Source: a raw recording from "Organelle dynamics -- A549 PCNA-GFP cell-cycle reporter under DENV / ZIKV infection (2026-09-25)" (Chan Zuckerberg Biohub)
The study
Live A549 human lung adenocarcinoma cells, endogenously tagged with PCNA-GFP, were left uninfected or infected with dengue or Zika virus at MOI 5 (70,000 cells seeded per well) and imaged in 3D on the mantis correlative label-free and light-sheet microscope. The collection covers 33 fields per condition, one well each, to record organelle and cell-cycle dynamics under infection.

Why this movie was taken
It is one field of the dengue well (C3), not chosen for what it shows, so it may be uneventful. Left panel: PCNA-GFP fluorescence (white), a reporter of S-phase DNA replication foci. Right panel: label-free phase of the same field, one plane. No channel reports which cells are infected. There are 91 frames, 30 min apart, from 3 h to 48 h after infection; 0.227 µm per pixel. Virus was added before the first frame. Fluorescence is a projection that may not span the cells' whole depth, reduced in size and shown with gamma 0.55 and fixed contrast; the brightest parts can saturate. Bleaching, drift and focus are uncorrected. Fields of one well can overlap, so they are not independent replicates.

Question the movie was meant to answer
In a culture exposed to dengue virus, do PCNA-GFP signal and pattern, cell division, cell shape and cell survival change over time, and if so when and in which cells?

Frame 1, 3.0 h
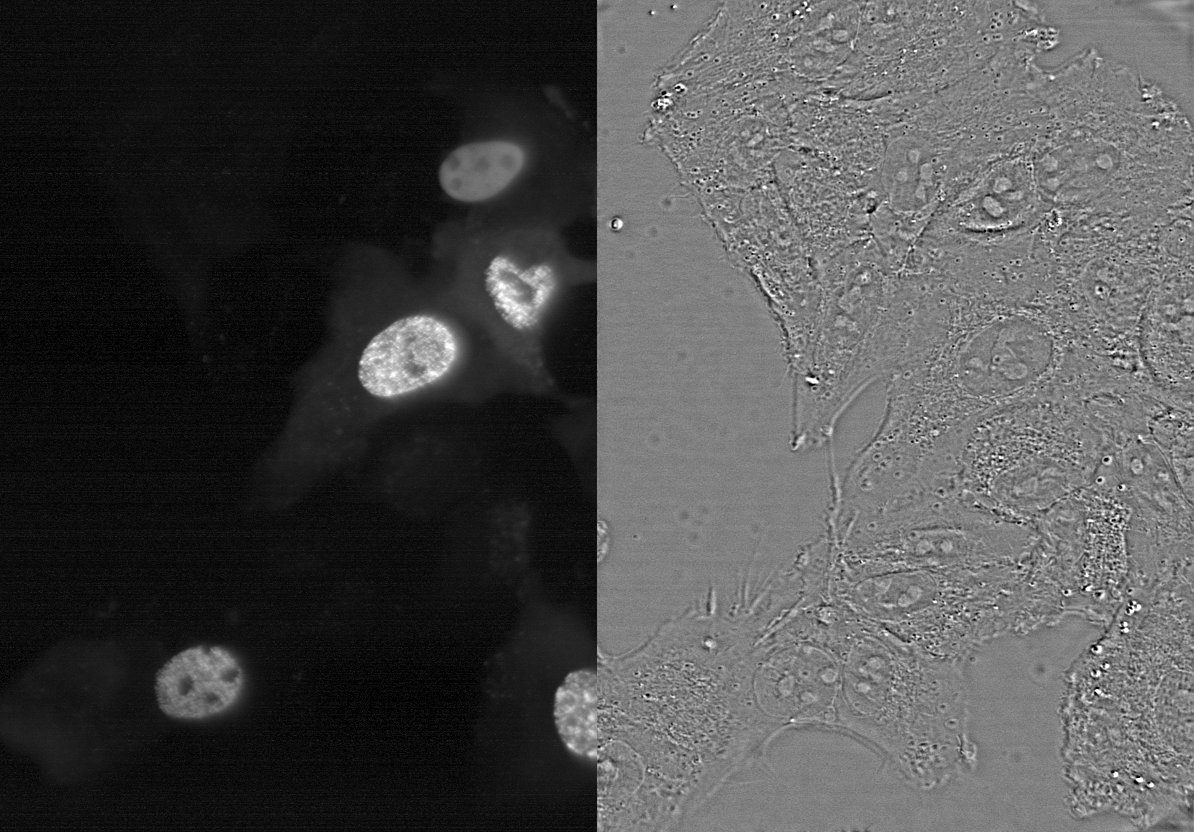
These A549 lung carcinoma cells are growing as a spread, adherent epithelial sheet with open substrate beside it, and most appear to be cycling normally. PCNA is the sliding clamp that holds DNA polymerases on the template. In other work, it is diffuse in G1 and G2 nuclei and gathers into replication foci in S phase: fine and numerous early, around nucleoli and the nuclear edge in mid S, and fewer and larger late.

Four of the five clearly labelled nuclei carry textured or punctate PCNA, so these cells are probably replicating DNA. The large central nucleus is densely speckled, the indented one beside it has its signal concentrated around a dark nucleolar region and at its rim, and the lower one has finer mottling, suggesting early S. The uppermost is smooth apart from its nucleoli, consistent with G1 or G2. Many nuclei seen in phase lack obvious PCNA-GFP; those cells may be untagged, express little PCNA or lie outside the projected depth.

Dengue replicates its RNA on ER membranes in the cytoplasm. At 3 h, virus is probably still entering or beginning translation. The cells remain flat, with intact nuclei and no visible mitosis or death, providing a baseline for later changes, although infected cells cannot be identified.

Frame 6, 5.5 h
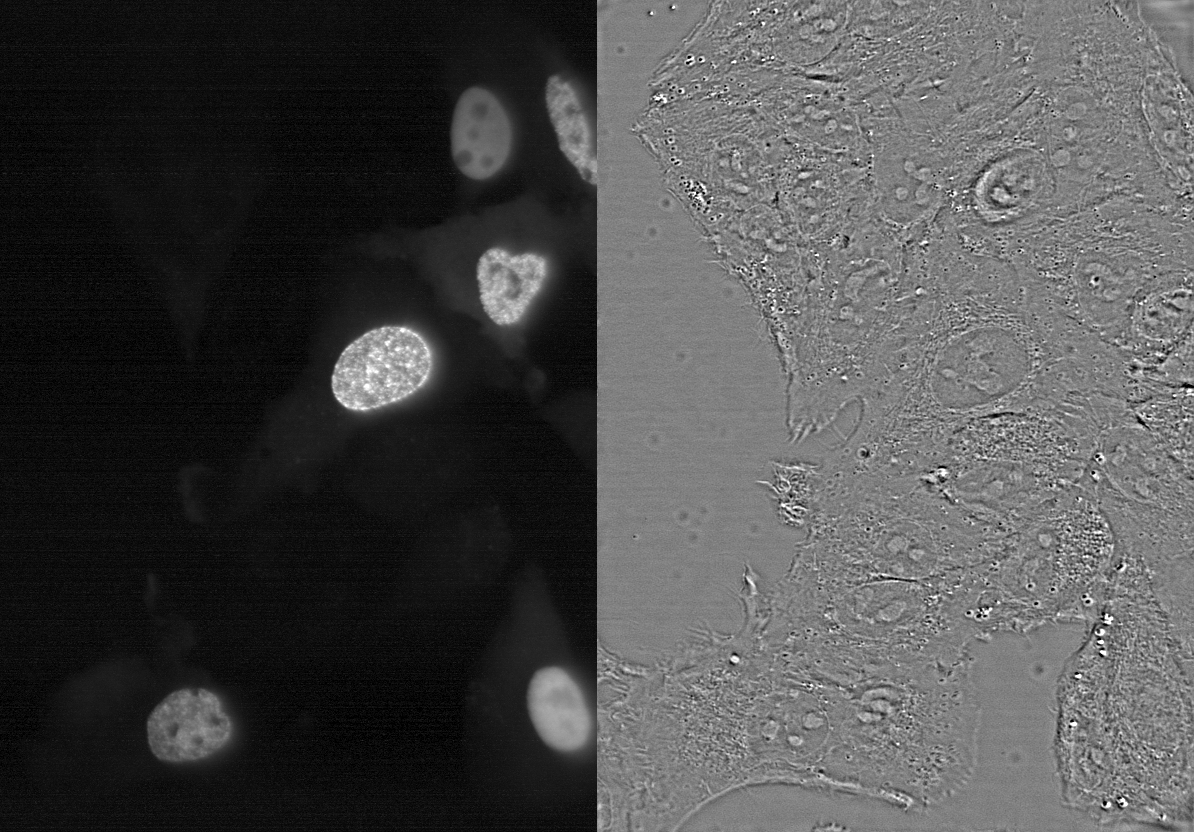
One cell has finished replicating its genome. The nucleus at the lower right edge carries coarse, late-S-like PCNA foci through 3.5 h, but by 4.0 h its signal is smooth except over nucleoli, and it stays so. Clamps have probably been unloaded from completed DNA while PCNA remains abundant in the nucleoplasm, marking entry into G2.

The large central nucleus is moving through S phase. Its dense speckling resolves into discrete foci and a beaded rim, as expected when replication shifts from early-firing euchromatin to peripheral heterochromatin in mid S. The indented and lower-left nuclei remain textured, so replication probably continues there, while the uppermost stays smooth. Beside it, an elongated, textured nucleus enters the field at 5.0 h, so this cell is probably replicating too.

At the right edge a cell without obvious PCNA-GFP rounds up by 4.0 h and is flat again by 5.5 h. This is probably a mitosis, although only part of the cell is in view and daughters cannot be counted. Cells along the free edge keep extending and retracting ruffled protrusions, so their actin machinery is active. No death is visible. If these cells are infected, dengue has not visibly blocked replication or S-phase exit by 5.5 h.

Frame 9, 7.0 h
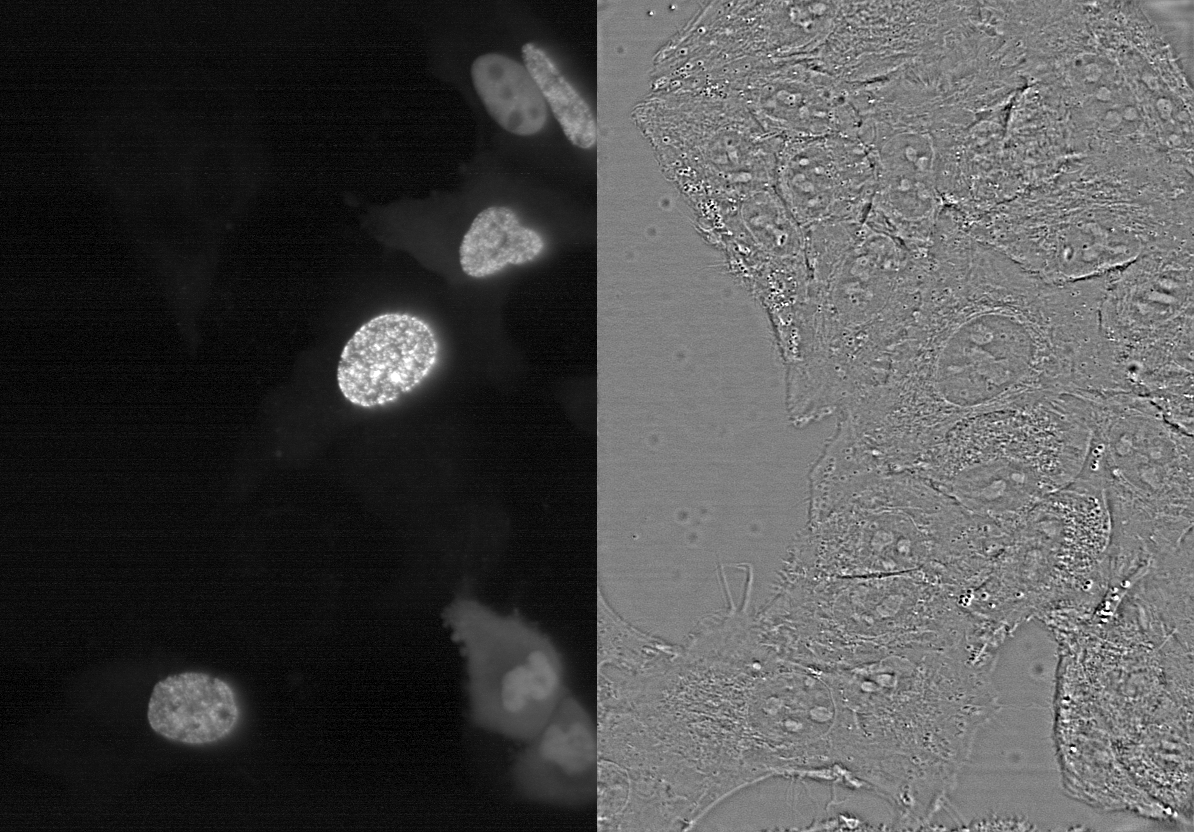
The cell that left S phase near 4.0 h has now divided, supporting the earlier G2 call and putting its G2 at about 2 h. By 6.0 h it has rounded up and its PCNA-GFP has spread from the nucleus through the whole cell, as expected once the nuclear envelope breaks down. By 6.5 h two daughters lie side by side, each with a re-formed nucleus. They are already flattening at 7.0 h, yet much PCNA remains in their cytoplasm, so nuclear re-import is probably incomplete.

In the upper sheet, a cell without obvious PCNA-GFP rounds up by 6.5 h and flattens by 7.0 h. This is probably another mitosis, but daughters cannot be clearly resolved.

The large central nucleus is still replicating, with coarser, brighter foci and a persistent beaded rim, consistent with mid-to-late S. The indented and lower-left nuclei remain textured. Dengue exposure has not prevented mitosis here, though whether the dividing cell was infected is unknown.

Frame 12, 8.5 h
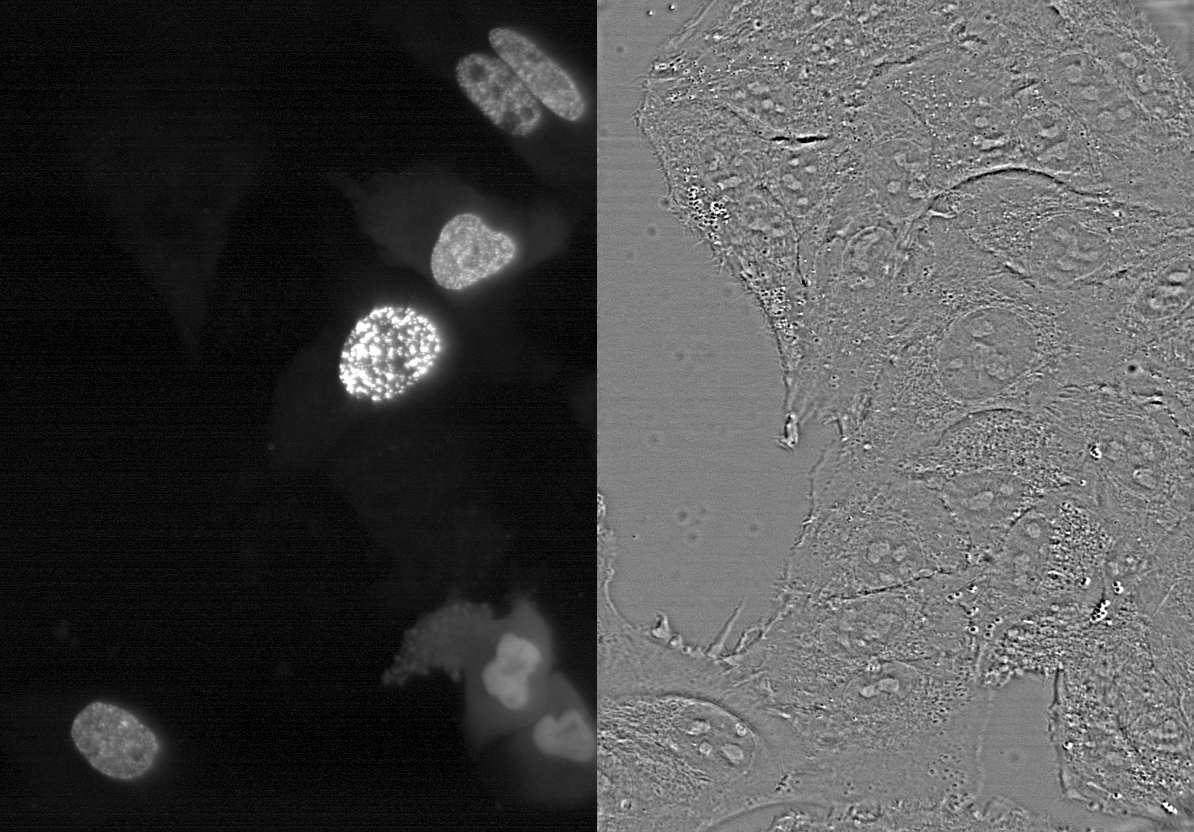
One cell has started copying its genome while another nears the end. The uppermost nucleus, smooth apart from its nucleoli at 7.0 h, becomes textured by 7.5 h and stays finely speckled, so PCNA clamps are probably loading at early-firing origins. That favors G1 over G2 for its earlier state. In the large central nucleus, PCNA gathers into bright, separate clusters with darker nucleoplasm between them, as expected when late S concentrates replication in heterochromatin. The indented and lower-left nuclei remain textured.

The new daughters are re-establishing interphase: their nuclei brighten and expand as PCNA is probably re-imported, although much remains cytoplasmic. One spreads a broad, ruffled lamella.

In the upper sheet, two adjacent nuclei now lie where a cell rounded at 6.5 h, supporting division there. Another cell at the top rounds briefly at 7.5 h and is flat by 8.0 h, probably another mitosis. No death is visible, so dengue exposure has not halted cycling in this culture.

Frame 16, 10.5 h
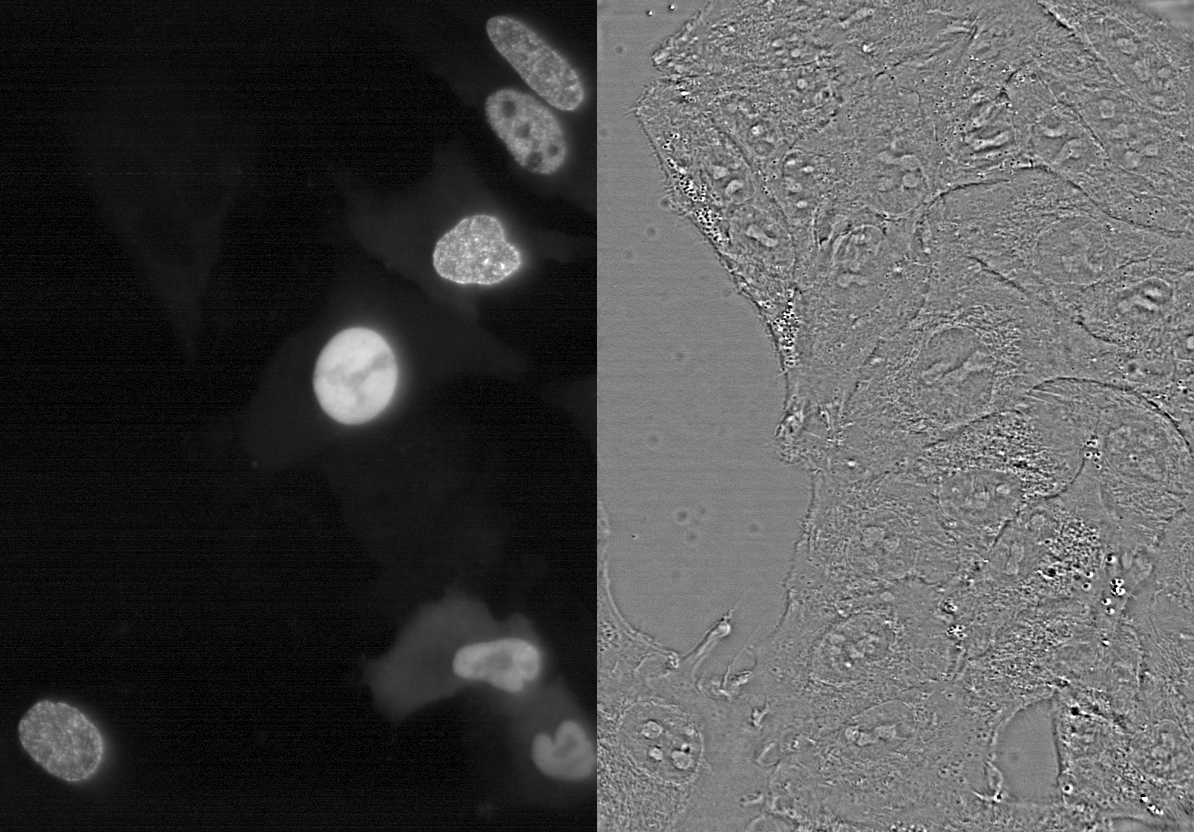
The large central cell finishes replicating its genome and enters G2. Its crowded late-S clusters thin by 9.0 h to scattered foci, mostly near the nuclear rim, while the nucleoplasm between them brightens. Only a few foci remain at 9.5 h, and none by 10.0 h. PCNA is therefore probably released as the last heterochromatin is copied, and redistributed rather than destroyed. This cell was in S phase for at least 6 h of the movie; at 10.5 h its nucleus is intact, so mitosis has not begun.

The indented nucleus develops a beaded rim and brighter internal foci, suggesting progress into mid S. The uppermost nuclei and the lower-left one stay finely textured, probably still replicating. The daughters' nuclei lack foci, consistent with G1, and their cytoplasm still holds PCNA.

At the top of the sheet another cell rounds at 9.5 h and is flat by 10.0 h, probably a mitosis, though daughters are not resolved. No death is visible, so S-phase completion continues in this dengue-exposed culture.

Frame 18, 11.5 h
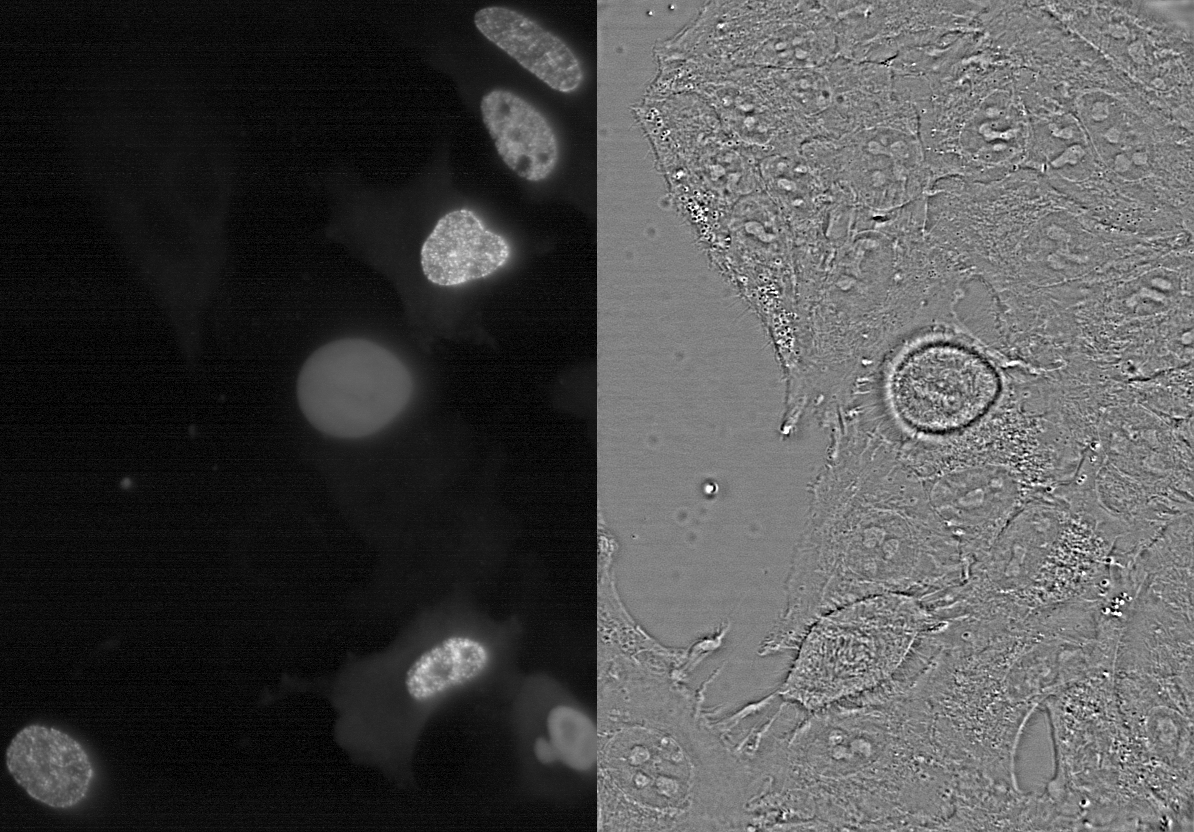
The large central cell has entered mitosis, confirming the earlier G2 call. Its nucleus is still intact and smooth at 11.0 h; by 11.5 h the cell has rounded up, trailing retraction fibers, and its PCNA-GFP fills the whole cell at lower intensity. Nuclear-envelope breakdown has probably let PCNA dilute into the cytoplasm. With the last foci gone by 10.0 h, its G2 lasted roughly 1–1.5 h.

One daughter of the 6.5 h division starts replicating. Its nucleus is smooth at 10.5 h but filled with bright foci by 11.0 h, as clamps probably load at licensed origins, giving a G1 of only about 4–4.5 h. Its sister still lacks foci, so the pair has diverged in S-phase entry.

In the lower sheet, a cell without obvious PCNA-GFP contracts onto retraction fibers and loses visible nucleoli by 11.5 h, probably entering mitosis, though early death cannot be excluded. The indented nucleus keeps its beaded rim and foci, and the uppermost and lower-left nuclei remain textured.

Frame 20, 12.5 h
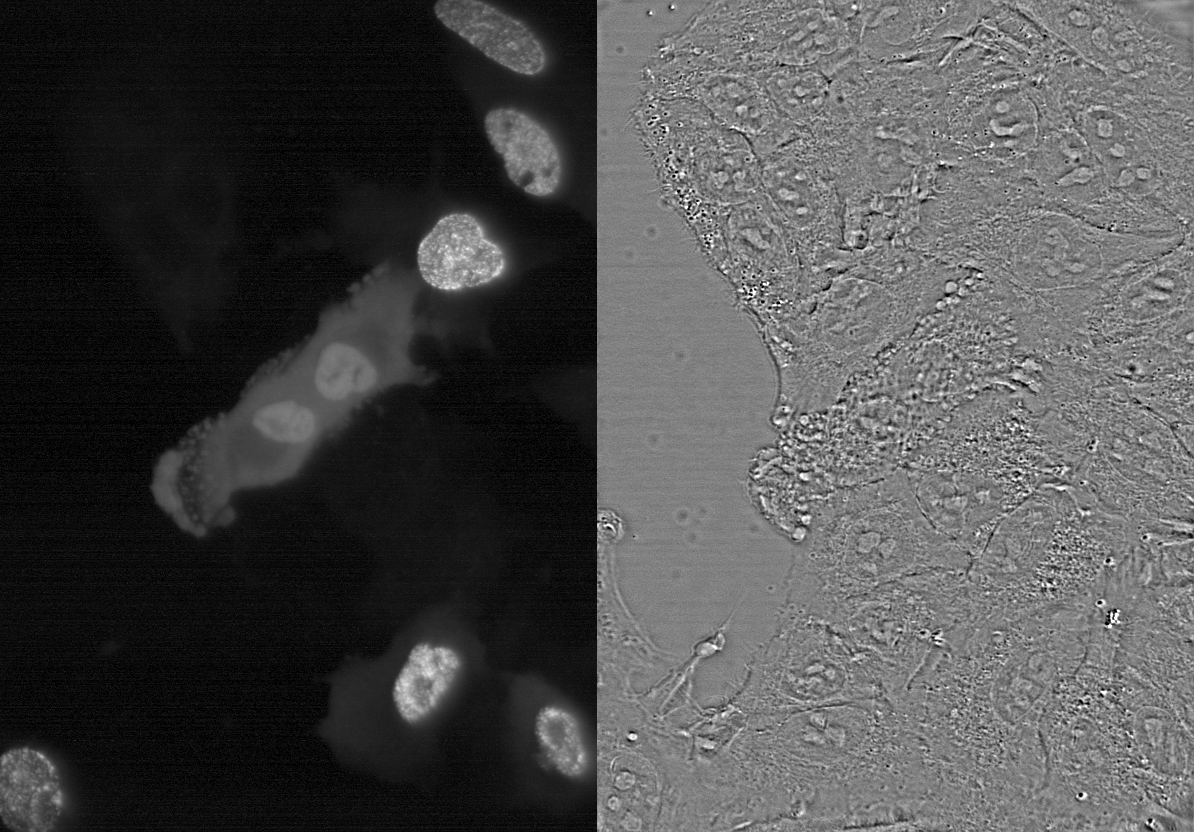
The large central cell has completed division, supporting the mitosis call at 11.5 h. By 12.0 h two daughters are spreading apart with faint, re-forming nuclei, and by 12.5 h PCNA is more concentrated in both, as expected when rebuilt envelopes resume nuclear import. Much PCNA remains cytoplasmic, and the projection cannot show whether abscission is complete. The outer daughter pushes a blebbed, ruffled edge over the open substrate, probably through post-mitotic actin remodeling.

The slower sister from the 6.5 h division now enters S phase: its nucleus is smooth at 12.0 h but packed with foci by 12.5 h, giving a G1 of about 6 h, roughly 1.5 h longer than its sister's. The gap between these cells closes as they spread.

The contracted cell in the lower sheet is flat again by 12.0 h, favoring mitosis over death, though its daughters cannot be traced securely. The indented and upper nuclei remain textured, so replication and division continue in this dengue-exposed culture.

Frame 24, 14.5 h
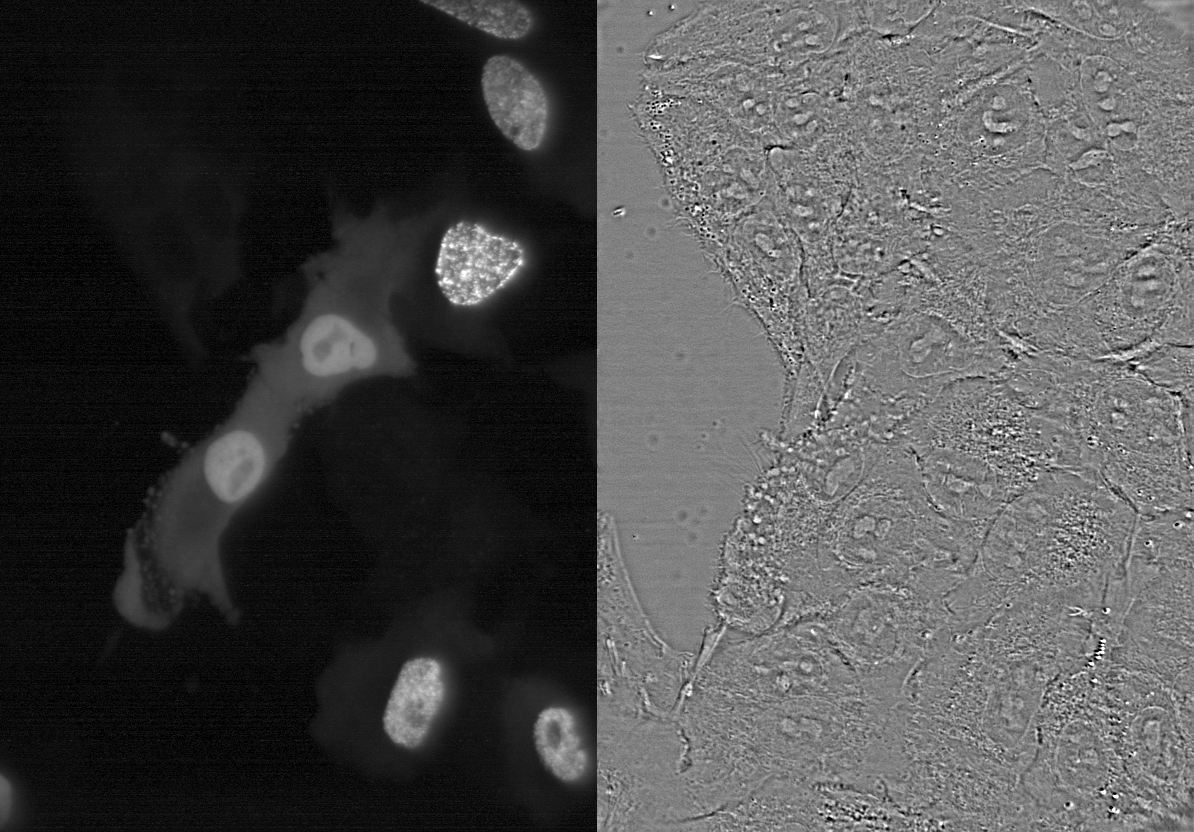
The lower-left cell finishes replicating its genome. Its fine PCNA texture thins to sparse, bright, late-S-like foci at 13.0–13.5 h, then turns smooth by 14.0 h, as clamps are probably unloaded at entry into G2. If this is the finely mottled nucleus seen at 3 h, its S phase lasted at least about 10 h. It then mostly leaves the field.

In the indented nucleus, brighter, more discrete foci and a beaded rim stand out against darker nucleoplasm, consistent with mid-to-late S. The upper and lower-right nuclei stay textured.

The daughters born near 12.0 h look like G1 cells: their nuclei enlarge and brighten without foci, probably through continued PCNA import. The inner nucleus is lobed from 13.0 h, perhaps from uneven reassembly after mitosis. The outer daughter extends and remodels protrusions over open substrate.

In the upper sheet, a cell without obvious PCNA-GFP contracts at 13.5 h and relaxes by 14.0 h, possibly in mitosis, though daughters are unresolved. No death is evident.

